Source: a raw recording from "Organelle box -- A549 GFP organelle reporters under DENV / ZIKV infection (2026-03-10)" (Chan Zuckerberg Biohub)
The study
Live A549 human lung adenocarcinoma cells, each well carrying one GFP-tagged organelle marker (NPM1, H2BC21, ACTB, SLC3A2 or G3BP1), were imaged in 3D on a spinning-disk confocal every 6 hours with Dengue virus, with Zika virus, or uninfected. The collection lets organelle appearance be compared across these conditions.

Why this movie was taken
It is one of 16 Dengue fields with this marker (well C4); Zika (well D4) and uninfected (wells A4, B4) fields share its layout and fixed contrast. Nobody picked it for what it shows. Left: GFP-tagged SLC3A2, a plasma membrane marker, as a maximum projection that may not span the cells' whole depth, gamma 0.7; the brightest parts can saturate. Right: label-free phase, one plane. Scale 0.353 µm per pixel. Four frames, at 0, 6, 12 and 18 h after the first; filming began a few hours after virus was added, dose not given. No channel reports which cells are infected. Cells can move, divide or detach unseen between frames. Bleaching, drift and focus are uncorrected; fields of one well may overlap and are not independent replicates.

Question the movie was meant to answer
Do the SLC3A2 signal, cell shape, cell number or phase texture change over 18 h in this Dengue-exposed well, and if so, in which cells?

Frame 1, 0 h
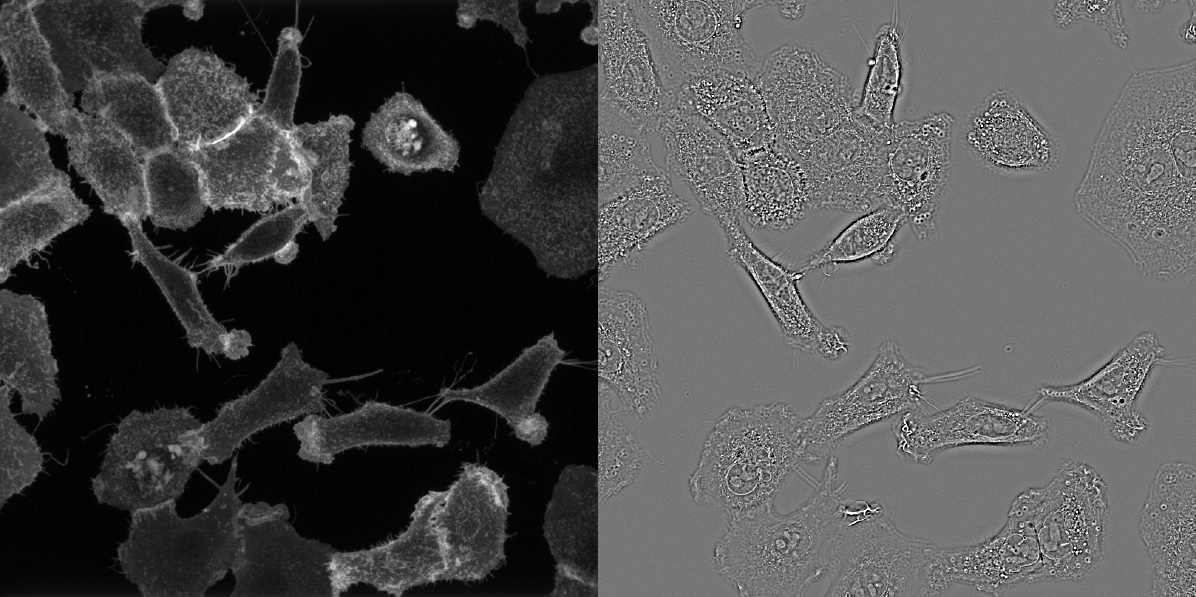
These A549 cells carry GFP on SLC3A2 (CD98 heavy chain), a single-pass glycoprotein that escorts amino-acid transporters such as LAT1 to the plasma membrane and binds β integrins, linking nutrient uptake to adhesion. Known dengue biology is that the virus enters by endocytosis, replicates on remodelled ER membranes and buds into the ER. Any change in SLC3A2 would therefore probably be indirect, through altered synthesis, trafficking, stress or cell death.

A few hours after exposure, the culture is sparse, attached and mostly spread. SLC3A2 outlines the cell surface, including short microvillus-like projections and thin fibres at the edges. It is stronger where neighbours in the upper island meet, probably because apposed or steep membranes add up in projection. Spindle-shaped cells with ruffled or blebbed knobs at one end and trailing fibres look motile or partly retracting. Signal per cell varies, and a very large, flat cell is dim, perhaps from lower expression or thinly spread membrane. Two cells, the isolated one beside the island and a spread one lower down, hold bright clumps inside their outlines, possibly endosomal or lysosomal SLC3A2, or folded surface membrane. Phase shows granular cytoplasm and visible nuclei, without widespread rounding. This is the baseline, and none of these features identifies infection.

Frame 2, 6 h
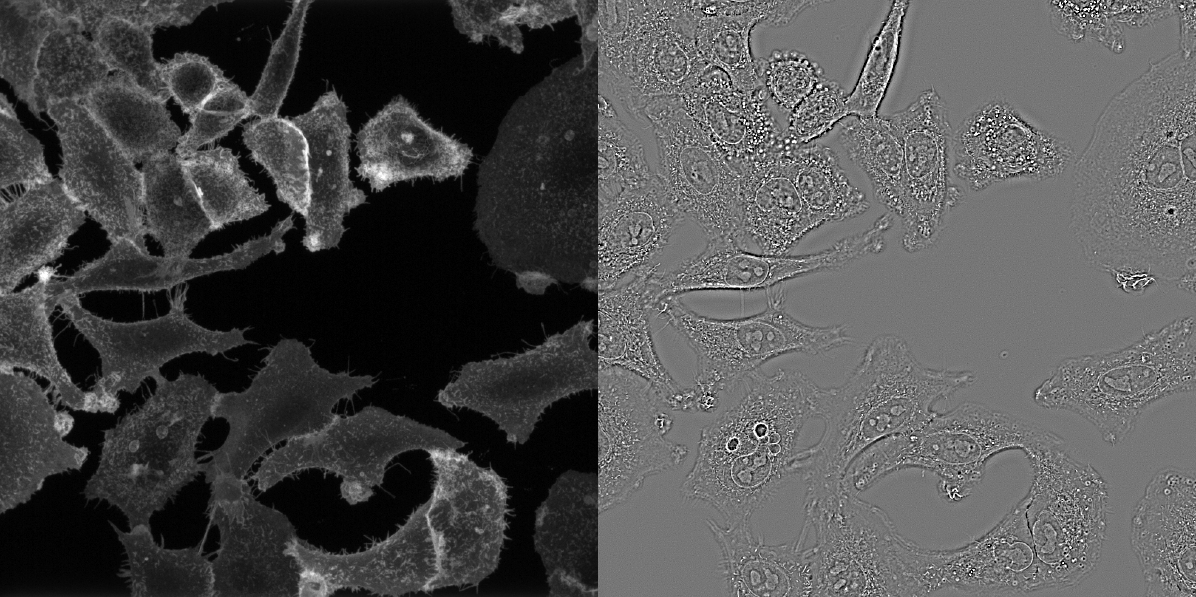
The cells remodel their contacts, spread and move over these 6 h while keeping SLC3A2 at the surface; they now cover about 60% of the field, up from 49%. The upper island loosens, with gaps opening between former neighbours, and many of the lower cells become broader or arched and meet new partners. Thin fibres, probably retraction fibres or filopodia, bridge some gaps, consistent with ordinary A549 migration by adhesion turnover, though individual spindle cells cannot be tracked securely. Two small, granular cells side by side in the island could be daughters of an unseen division.

In the lower spread cell, most internal SLC3A2 clumps give way to two rings, which sit on two round, sharply bounded vacuoles in phase, while one clump remains. This favours SLC3A2-bearing compartments, perhaps macropinosomes or swollen endolysosomes, over the surface folds suggested earlier. Paler round bodies against the nucleus were already there at 0 h and carry no SLC3A2 ring, so they could be a different kind of vacuole or nuclear lobes. The isolated cell's clumps shrink to a compact spot and thin arcs, and the giant flat cell holds a small SLC3A2-bright body, about 3.5 µm across, near its paired nuclei. Since the clumps were already there at 0 h, they cannot be tied to dengue. No wave of rounding, detachment or general SLC3A2 loss appears.

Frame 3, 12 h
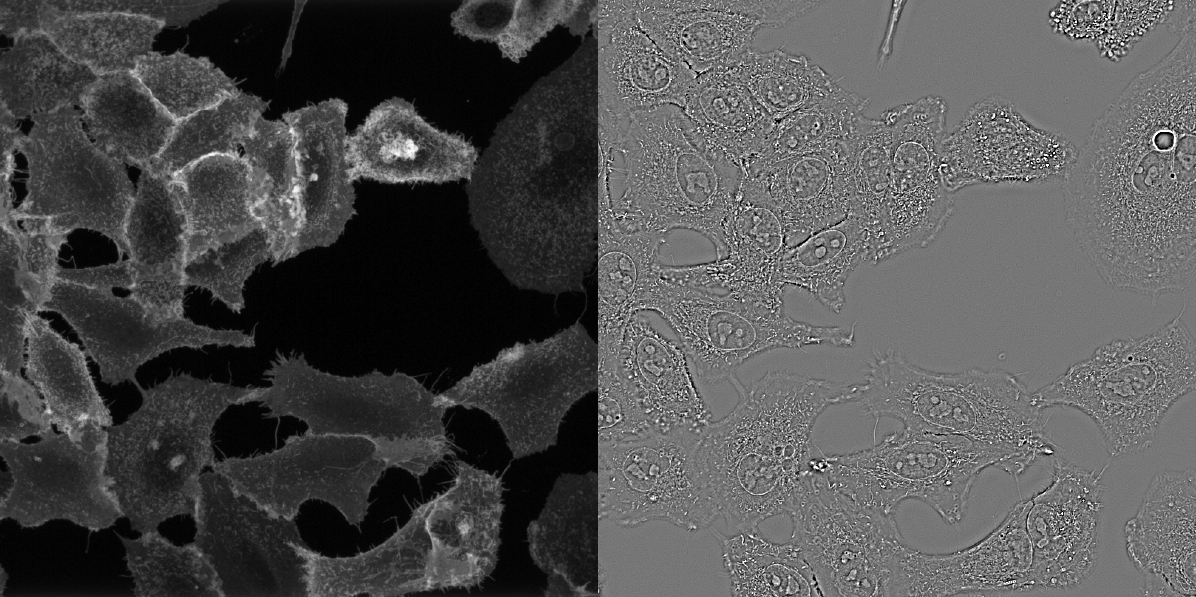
The cells rebuild their contacts instead of dispersing, so the loosening at 6 h was not lasting. The upper island is more closely packed, with SLC3A2 bright along new borders and where cells overlap, as expected from stacked membranes in projection. Lower cells shift and meet new partners, and one spindle cell has nearly left the field, probably by migrating.

The internal compartments keep changing. In what appears to be the same lower spread cell, the two SLC3A2-ringed vacuoles are gone and SLC3A2 lies in two compact clumps, perhaps after vacuole shrinkage or fusion; the paler, SLC3A2-free bodies against its nucleus persist, so they are a separate population. The isolated cell, now touching neighbours on both sides, regains a large SLC3A2 cluster, while its nucleus is hard to discern in phase; stress or a focus change could explain that. The giant flat cell now has a vacuole about 8 µm across beside its paired nuclei, close to where a small SLC3A2-bright body lay at 6 h. A thin SLC3A2 rim outlines it, much fainter than that body, as expected if an endocytic compartment swelled and spread the same cargo over more membrane, though 6 h gaps leave its identity unproven.

A cluster at the upper edge looks more coarsely beaded and could be stressed, but widespread death is absent. Infection status remains unknown.

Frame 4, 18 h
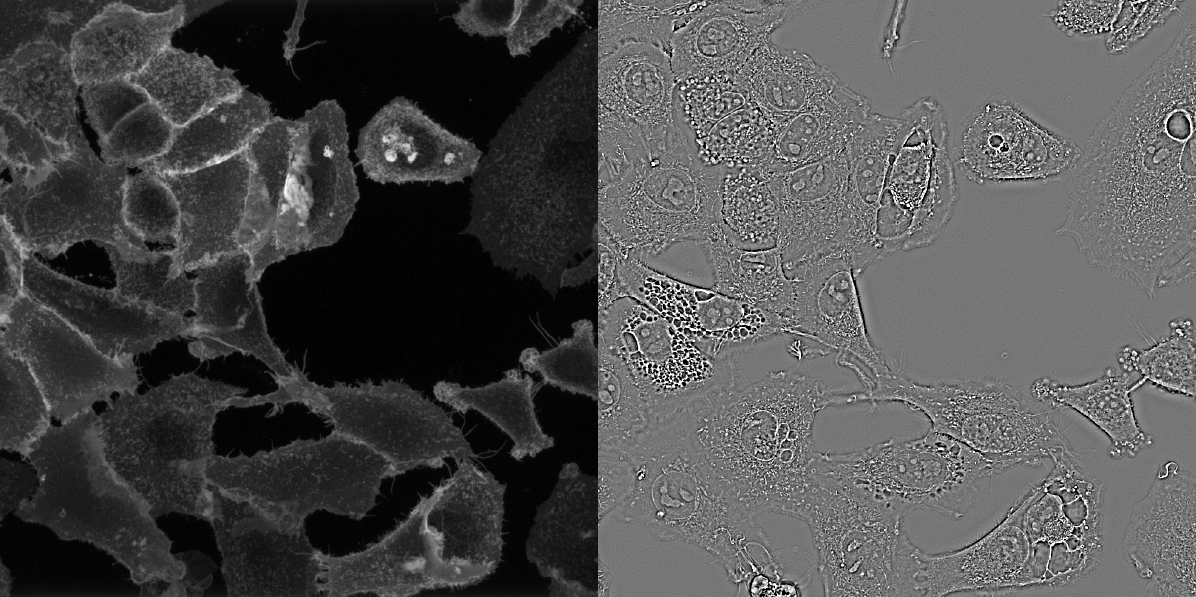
Several cells now become strongly vacuolated while SLC3A2 stays at their surface, the clearest change in phase texture so far. Two neighbours at the lower left of the island have cytoplasm packed with round bodies, mostly 1–2 µm across, around intact-looking nuclei. SLC3A2 does not outline them, and they look less refractile than the cytoplasm, unlike the nucleoli, so they are probably fluid-filled vacuoles of swollen ER or endosomes; lipid droplets fit less well. In Zika infection, extensive vacuoles come from the ER (PMC6971992), but other stress could look the same.

Large clear vacuoles crowd the nucleus of a cell at the lower right, and similar spaces surround a compact granular body in the flat cell at the island's edge. A third lower cell has small dark bodies along its margins. In the lower spread cell, the pale bodies beside the nucleus remain but its bright SLC3A2 clumps are gone, while the giant cell's vacuole has swollen further. The isolated cell parts from the island but still reaches the giant cell; vacuoles appear among its SLC3A2 clusters, and its nucleus is clear again, so its loss at 12 h was reversible or a focus effect.

Where one spread cell lay at the right there are now two small cells with blebbed corners, joined by a straight, thin bridge, probably daughters of an unseen division. Most cells remain attached. SLC3A2 keeps its surface pattern, but its typical level over the cells is about 13–18% below that at 0 h.

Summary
SLC3A2 escorts amino-acid transporters to the plasma membrane and binds β integrins. It stays on the surface of these A549 cells throughout, with microvillus-like projections and brighter borders where membranes meet or overlap. From 0 to 6 h, the upper island loosens and the lower cells spread and change partners; by 12 h it has packed together again. This looks like ordinary contact turnover and migration.

Inside a few cells, SLC3A2-bearing compartments behave as dynamic endolysosomes or macropinosomes. The lower spread cell has clumps at 0 h, two SLC3A2-ringed vacuoles at 6 h, compact clumps at 12 h and none at 18 h, while paler SLC3A2-free bodies beside its nucleus persist throughout. The giant, binucleate flat cell has a small SLC3A2-bright body at 6 h, then a thinly rimmed vacuole of about 8 µm at 12 h, larger still at 18 h.

At 18 h vacuolation is strongest, in two neighbours below the island, a cell at the lower right and probably one at the island's edge.

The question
The movie answers this partly. Phase texture changes most clearly: between 12 and 18 h, a minority of cells become densely or grossly vacuolated. A second Dengue field of this well gains densely vacuolated cells over the same interval; a third shows none so clearly, and three uninfected fields show only an occasional single vacuole. Shape changes in many cells, but reversibly. SLC3A2 keeps its surface location, but its typical level over the cells falls by about 13–18% by 18 h. It falls by 9–27% in the other two Dengue fields, against between a 5% fall and a 17% rise in the uninfected ones. Bleaching alone is therefore unlikely if all wells were imaged alike; spreading, focus and well differences remain possible. Cell number does not collapse: visible nuclei go from about 25 to about 30 by eye, and cells cover 49% of the field at 0 h, 65% at 12 h and 64% at 18 h, whereas cover keeps rising in the uninfected fields. The Dengue fields share one well and infected cells are not identified, so a dengue effect is suggested, not shown. Internal SLC3A2 clumps and binucleate giant cells also occur without virus.

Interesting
1. Vacuoles differ in SLC3A2 content. The two neighbours' packed bodies lack SLC3A2 outlines, whereas the lower spread cell's vacuoles at 6 h and the giant cell's vacuole have them. Different origins are likely (moderate confidence): fluid-filled ER or endosomes for the first, surface-derived compartments for the others. Lipid dye, ER and LAMP1 markers, dextran uptake and dengue NS3 or E staining would test this and show which cells are infected.

2. At the island's right edge at 18 h, a compact granular body lies between clear spaces inside a flat cell, where that cell's nucleus lay at 12 h. It is probably the cell's own nucleus and cytoplasm hemmed in by large vacuoles, as at the lower right, rather than an engulfed neighbour (low to moderate confidence). Full z-stacks with nuclear and membrane labels, imaged every few minutes, would decide.

3. The two bleb-cornered cells at the right at 18 h are joined by a straight bridge and replace one spread cell, so they are probably respreading daughters (moderate confidence). The knobbed cells at 0 h may be similar (low confidence). Frequent imaging with a histone marker would test this and improve the cell count.

